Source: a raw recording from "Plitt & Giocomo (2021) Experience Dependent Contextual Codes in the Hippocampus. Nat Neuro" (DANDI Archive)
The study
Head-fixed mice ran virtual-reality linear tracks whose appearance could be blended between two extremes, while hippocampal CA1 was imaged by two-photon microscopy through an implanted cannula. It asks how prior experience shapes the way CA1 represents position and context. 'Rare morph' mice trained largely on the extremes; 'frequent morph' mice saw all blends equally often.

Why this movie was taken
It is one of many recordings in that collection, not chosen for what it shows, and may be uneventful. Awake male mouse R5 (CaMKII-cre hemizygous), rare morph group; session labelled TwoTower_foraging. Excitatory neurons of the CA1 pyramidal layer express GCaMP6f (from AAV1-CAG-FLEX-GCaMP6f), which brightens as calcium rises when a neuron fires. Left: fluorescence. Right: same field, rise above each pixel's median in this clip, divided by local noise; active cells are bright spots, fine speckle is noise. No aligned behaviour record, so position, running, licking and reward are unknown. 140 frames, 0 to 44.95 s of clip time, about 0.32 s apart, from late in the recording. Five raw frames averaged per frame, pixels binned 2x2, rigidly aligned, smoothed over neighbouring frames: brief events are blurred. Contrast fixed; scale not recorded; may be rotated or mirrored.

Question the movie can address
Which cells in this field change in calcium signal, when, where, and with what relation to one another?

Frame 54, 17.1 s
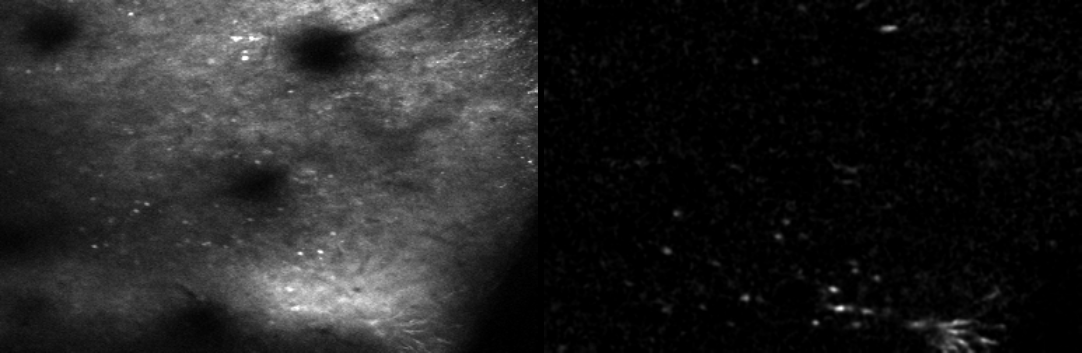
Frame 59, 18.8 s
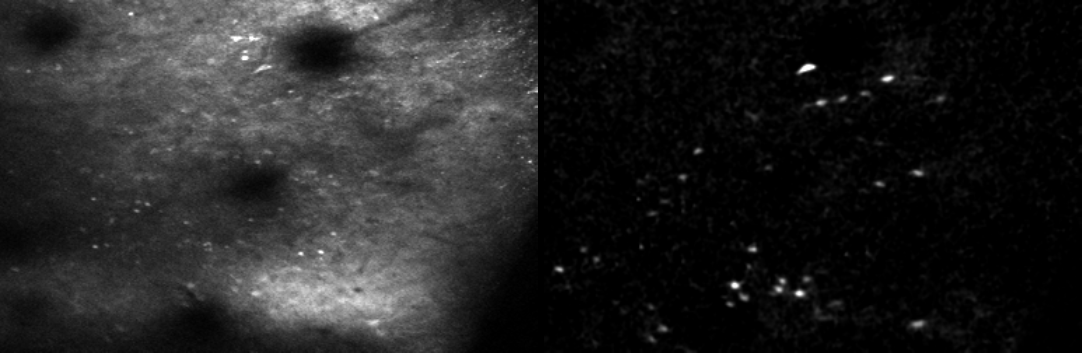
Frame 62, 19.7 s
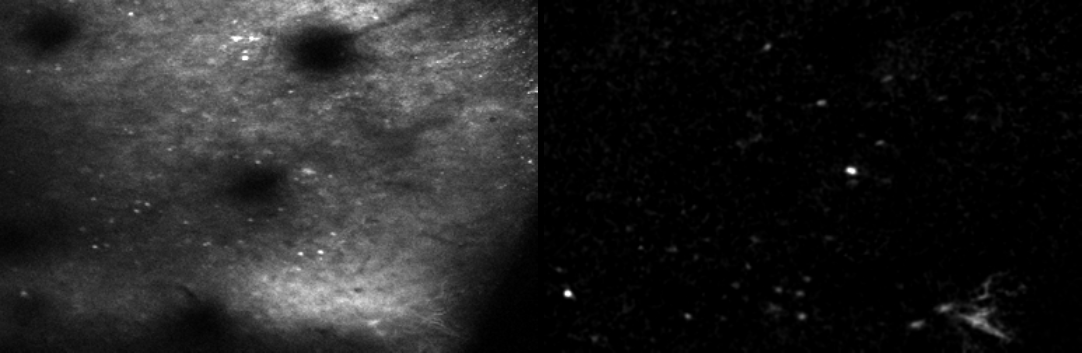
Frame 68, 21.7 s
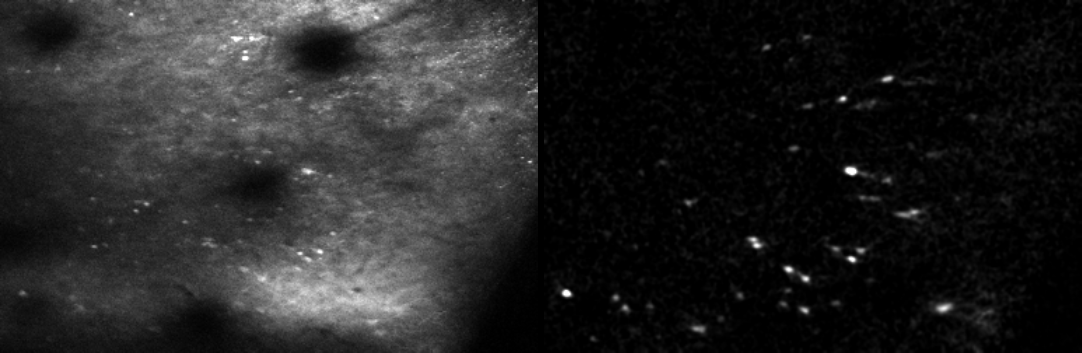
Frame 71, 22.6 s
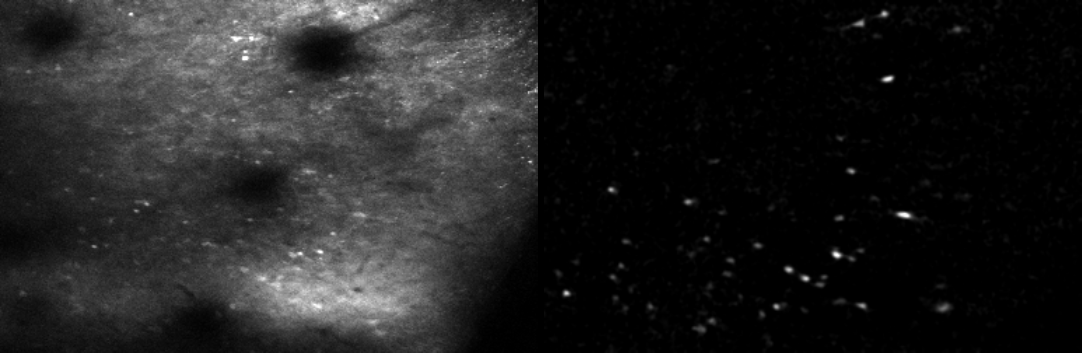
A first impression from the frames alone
Several neighbouring neurons light up whole dendrite-like trees one after another in a confined patch and time window. Seen: a fine tree near 15.8 s is followed by dense sprays near 17.5, 19.7 and 23.6 s. Each spray has its own branch pattern and converges on its own compact site. No comparable dense spray appears elsewhere or after about 25 s in the frames shown. Established: strong bursts and dendritic plateau potentials fill soma and dendrites with calcium, and CA1 plateaus can induce place fields. Inference: clustering in neighbours could mean shared strong input or local disinhibition. The spatial restriction may simply be where dendrites lie in the plane.

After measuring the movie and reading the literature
Neighbouring hippocampal cells light whole branch trees in turn
At one edge of the imaged patch, three nearby cell bodies and their branch trees light up one after another within about eight seconds, and similar events appear at that edge in a second recording of the same mouse, probably because the view there slices through branches rather than cell bodies.

What is missing comes first. Depth motion was not measured: my stability score caught a synthetic 1-pixel shift but missed a synthetic blur in both movies. Voltage and, in this clip, behaviour were not recorded, and the source paper could not be opened.

What is seen: at the lower right edge, a thin tree appears at frames 49-51, then sprays at about 53-58, 60-69 and 73-77. Three of the four converge on separate bodies 12-32 pixels apart; the thin tree crosses site A and may belong to another cell or to A. Trees rise 16-33% in raw fluorescence while branch-free tissue rises at most 3%. Two halves of one event correlate at 0.60-0.81, different events at no more than 0.26. Sprays are also visible in the fluorescence panel, so the activity display did not invent them, though division by local noise may flatter faint branches at this dark edge.

The branches brighten first. In 4 of 5 measurable events, over two movies of one mouse, they reach half-maximum 0.4-0.6 s before the body; in spray C the lead is 0.07 s. My masks took dendrites from early frames and somata from late ones, which favours a lag. A leaky integral of the dendritic trace describes the soma (R2 0.90-0.995), but one time constant, 5.5 s, is implausible. I infer prolonged firing read by a fast thin compartment and a slow bulky one. Slower somata are published in cortex (PMC6974354), and slow whole-arbor events in CA3 (PMC13475495). Dendritic initiation cannot be timed at 0.32 s per smoothed frame.

Why here? Branched signals in both R5 movies lie almost wholly where compact cells thin out. An oblique plane leaving the cell layer is the simplest inference. The sister movie repeats sprays at that edge; none of four movies of other mice did, two of them judged by detector alone. That is one mouse of four, so I claim no more than this mouse.

Why then? Chance of such close onsets is 0.057 for three or 0.018 for four, computed afterwards from a 45 s excerpt. In the sister movie sprays accompany movement, but another lap start shows only faint branches. CA1 place cells showed no anatomical clustering in a 2-photon study (PMC12933062).

The observation is confirmed. Cell-wide bursts or plateaus are plausible but not told apart; coordination among neighbours is unsupported. The full 15 Hz recordings with behaviour and a depth reference would decide.

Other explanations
1. Depth motion bringing branches into view (7%). Not directly tested; the stability score missed synthetic blur. Against: a different tree each time, each rising and falling while neighbouring branch-free tissue changes by at most 3%, and somata persisting after trees fade in 4 of 5.

2. Shared local drive or disinhibition (8%, could coexist). For: 3-4 onsets within 24 frames. Against: chance 0.02-0.06, post hoc; cells fire in turn; PMC12933062 finds no anatomical clustering of CA1 place cells. No direct test possible here.

3. Running onset as trigger (10%). Untestable in the main clip. In the sister movie sprays fall just after a lap start, during running and between laps; the lap starting at 2.8 s shows only faint branches.

4. Dendrite-first initiation (8%). For: 0.4-0.6 s lead in 4 of 5. Against: one with almost no lead, mask-selection bias, 0.32 s smoothed frames, and a leaky integral that explains the lag.

5. Overexpressing or unhealthy cells with slow nuclear signal (15% as contributor). For: A and C are bright at rest (134 vs 107; 113 vs 81) and spray somata are slow. Against: B is not bright (118 vs 124). No nuclear marker to test it.

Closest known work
Nearest: PMC13475495 (passages opened). In CA3 pyramidal cells of navigating mice, large slow calcium events fill the imaged arbor, also basal dendrites, with half-widths about 5.6 s at soma and 2.4 s in dendrite. Same: whole-tree events with a slower soma. Differs: CA3, GCaMP8s. What is left as new is only three neighbouring CA1 cells doing this in succession in one clip of one mouse, which is not shown to exceed chance.

PMC6974354 (passages opened): V1 layer 5, slower rise and decay in soma than dendrites. Same kinetic order, other area.
PMC12483510 (passages opened): CA1 place-field formation; somatic signals cannot confirm plateaus.
PMC12933062 (passages opened): no anatomical clustering of CA1 place cells.
PMC10153397 (passages opened): CA3 dendrite and soma populations.
PMC6664352 (passages opened): review of dendritic calcium signals.
PMC9795003 (abstract only): cultured hippocampal cells, calcium faster in dendrites.

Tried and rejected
Lateral motion: rejected. Defocus: not excluded by measurement, since the blur control was missed. One structure flickering: rejected for the sprays by between-event correlations; E1 versus cell A left open. Global brightness: field mean dF stays within about -0.02 to +0.03. Dense sprays elsewhere: one block with 223 pixel-frames by the solidity filter; the looser detector gave more hits elsewhere, which on the frames viewed looked like merged cells or speckle. Temporal clustering as a firm result: rejected, post hoc. Checks failed partway; only the panel offset from a check was reused.

Processing: averaging five frames, symmetric 1-2-1 smoothing and median subtraction blur timing but cannot draw a branched tree, and sprays are visible in the fluorescence panel. The 45 s excerpt could have produced the apparent clustering.

